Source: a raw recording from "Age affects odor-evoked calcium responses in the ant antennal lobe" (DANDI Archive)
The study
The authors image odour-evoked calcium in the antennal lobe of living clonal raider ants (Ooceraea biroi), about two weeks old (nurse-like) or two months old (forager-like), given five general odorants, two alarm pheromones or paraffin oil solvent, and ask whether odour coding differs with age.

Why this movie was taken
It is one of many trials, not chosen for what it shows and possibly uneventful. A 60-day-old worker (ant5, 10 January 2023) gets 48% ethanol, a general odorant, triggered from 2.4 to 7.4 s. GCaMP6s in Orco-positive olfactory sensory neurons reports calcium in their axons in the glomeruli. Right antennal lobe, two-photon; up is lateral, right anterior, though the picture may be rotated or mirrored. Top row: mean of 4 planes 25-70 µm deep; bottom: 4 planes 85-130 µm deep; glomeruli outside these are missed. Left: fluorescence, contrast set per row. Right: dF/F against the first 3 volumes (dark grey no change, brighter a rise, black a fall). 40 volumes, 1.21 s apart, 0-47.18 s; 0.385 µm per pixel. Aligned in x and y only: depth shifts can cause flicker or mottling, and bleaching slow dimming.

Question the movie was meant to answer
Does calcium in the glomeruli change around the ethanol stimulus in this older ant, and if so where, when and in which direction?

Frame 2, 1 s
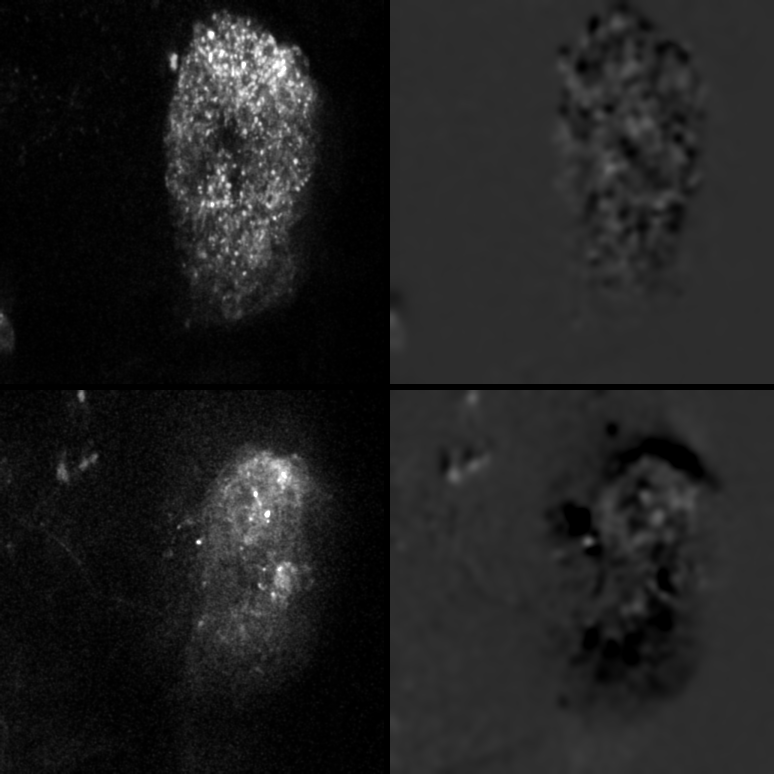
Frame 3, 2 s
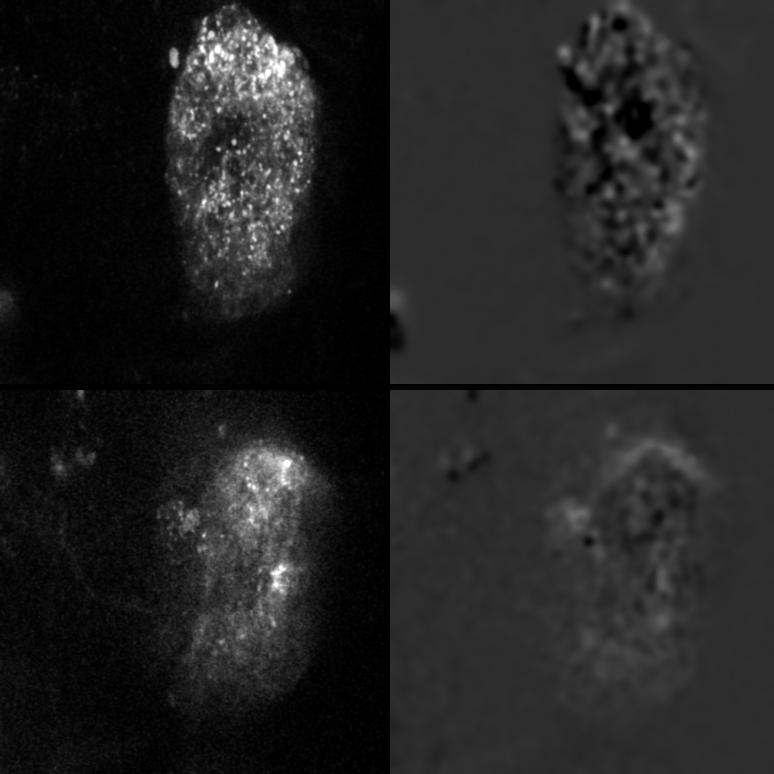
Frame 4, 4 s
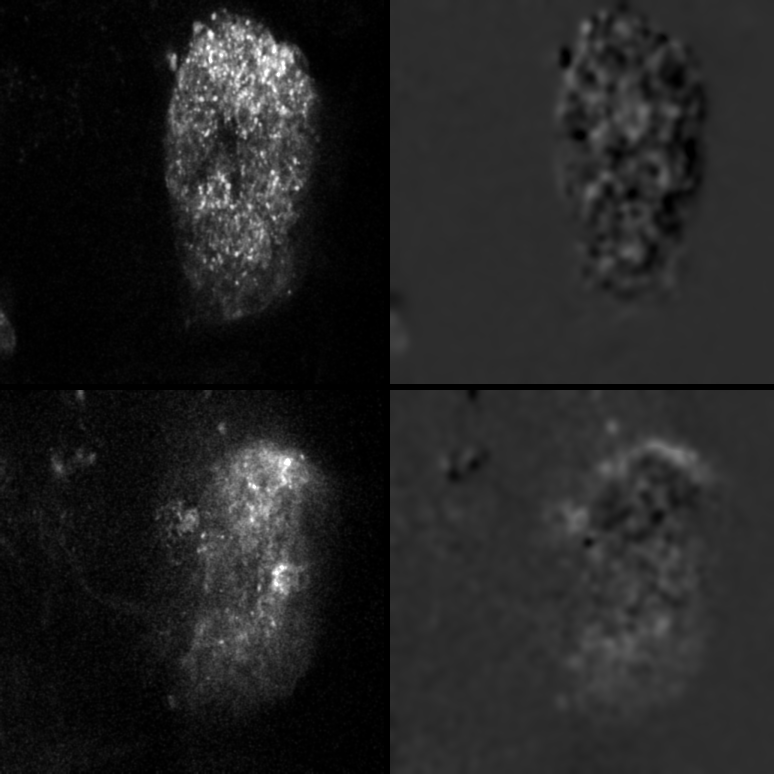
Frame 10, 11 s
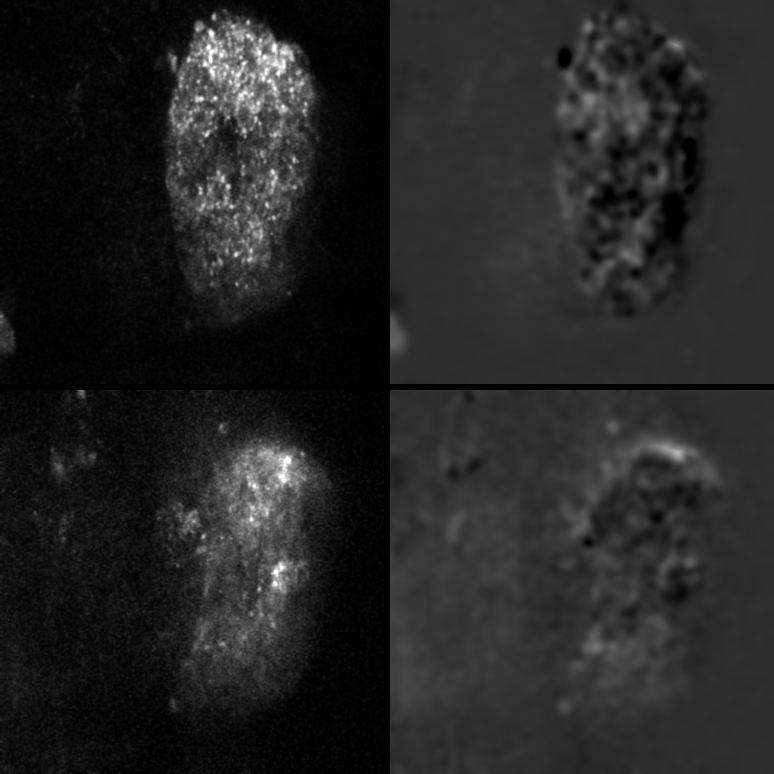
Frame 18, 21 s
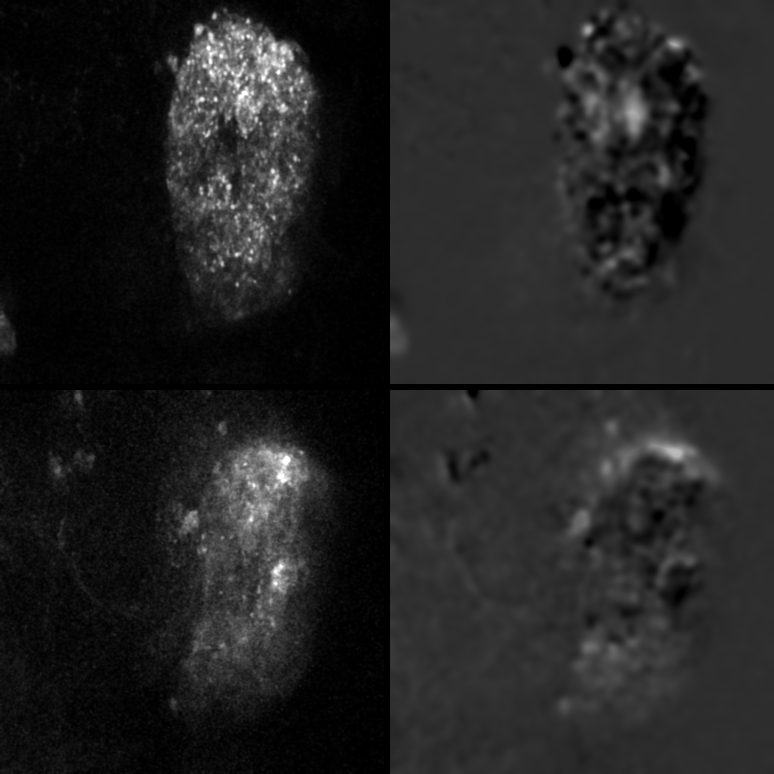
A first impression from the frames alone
One small terminal group probably answers ethanol and outlasts the trigger. Seen: the group is flat at 4 s, rises at 5 s, peaks near 35% at 8 s just after the trigger ends, then fades towards baseline by about 21 s while its puncta keep their layout. My notes record the same place rising with similar size and timing in a second ethanol trial from this ant. Established: neurons sharing a receptor converge on one glomerulus, and general odorants activate sparse subsets. Inference: one or two ethanol-sensitive glomeruli, still sparse at 60 days. The slow tail could be lingering vapour, indicator decay or calcium stores.

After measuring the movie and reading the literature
Ethanol lights a repeatable small ant-brain spot
In one two-month-old ant, ethanol vapour raised calcium in the same small patch of smell-nerve endings in both of two trials, fading within several seconds of the trigger ending; the patch probably holds two neighbouring glomeruli.

What could not be tested comes first. There is no solvent movie, the planes are averaged, and vapour timing is unknown. The claim is limited to one 60-day-old ant.

In that ant, ethanol raised calcium at the same small site in 2 of 2 trials. The site lies at the lateral, posterior edge of the superficial lobe. In the main movie it is near baseline at 3.6 s, about 22% up at 4.8 s, about 34% at 8.5 s, and back to baseline near 21 s. In neither trial does any of 14 late windows at the site approach this size. The lobe mean stays within 3% through frame 17. Removing motion components, in every model tried, leaves 26-41% at the site. Averaging over planes could still blend neighbouring depths, and a depth shift cannot be wholly excluded.

With ethylpyrazine, carried by the same air stream, site A does not rise in the stimulus window in the one trial available. That argues against airflow, but alignment there is weak (0.27) and A shows isolated later readings of 14-20%. The two ethanol maps correlate at 0.60, above all 444 shifted comparisons, yet only 0.24 outside the patch: it is the patch that repeats.

The first reader's single 12 um group is better described as a 13 x 20 um patch with two peaks 11-12 um apart in 2 of 2 trials. By 16-21 s the posterior peak keeps about a quarter to a third of its height, its neighbour 64-83%. The neighbour also responds to ethylpyrazine in 1 of 1 trial. I infer two glomeruli. Against this, the second peak is weak in the main movie and its late signal there vanishes in one regression model; its ethylpyrazine plateau also shrinks after regression. So the difference in duration is less secure than the rise.

The tail at A is ordinary. The authors' own peak window lies after the trigger, and fly sensory axons respond after offset even with nearly rectangular pulses. Vapour, indicator and terminal kinetics cannot be separated here; calcium stores are untested.

Two other old ants showed an upper-lobe rise with ethanol, but smaller than each movie's largest late event, so they do not count as repeats.

The nearest paper is the source itself, which counts ethanol-responsive glomeruli and finds no change with age; its supplementary maps could not be seen. What remains is the location and time course of one patch in one ant: observation confirmed, sparse-glomeruli reading supported, interest modest.

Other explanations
1. Depth shift imitating a rise (about 4%): against it, 2 of 2 trials, late-window null and regression. Plane averaging and xy-only alignment mean it is not fully excluded.
2. Solvent, airflow or mechanical response (about 6%): the decisive solvent trial is missing. Against it, the same stimulus air carries ethylpyrazine, which does not raise A in the stimulus window, and the authors screened each ant with paraffin oil for constant baseline.
3. One glomerulus (about 25%): for it, in main the second peak is weak (25 against 41) and B2's late signal falls to -3% with 8 whole-lobe components. Against it, two peaks in 2 of 2 trials and different ethylpyrazine responses.
4. Stores as the cause of the tail: untested; nothing here requires it.

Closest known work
PMC11265976 (opened) is nearest: same dataset, ages, indicator and odour; counts ethanol-responsive glomeruli. Left as new, at most: the position and time course of this patch in 1 ant. It also reports a slower decay in old ants, for 3-hexanone in PGb, a different odour and glomerulus. PMC2841603 (opened, passages): Camponotus fellah projection neurons give localised, reproducible odour spots; species and cell type differ, and no ethanol in the passages read. PMC5960692 (opened, passages): Drosophila sensory axons give odour-specific responses after offset with nearly rectangular, PID-measured pulses; species and odours differ. PMC13733831: abstract only; pupal spontaneous activity. The authors' earlier paper (their ref. 18) was searched for and not found.

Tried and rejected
Depth motion as the cause at A: not supported. Lobe-wide brightening: lobe mean stays within 3% through frame 17. Chance overlap: rejected. Misregistration hiding a rise at A in ethylpyrazine: local realignment (7 px) changes nothing at A, but local structure correlates only 0.27 there, against 0.44 for the second ethanol trial. Withdrawn: that regression 'largely removes' the later centre spot (x243, y112). Its corrected values range from -46 to 53% depending on the model, so its nature is unresolved; it is absent in the second ethanol trial. Withdrawn: the other two ants as repeats.

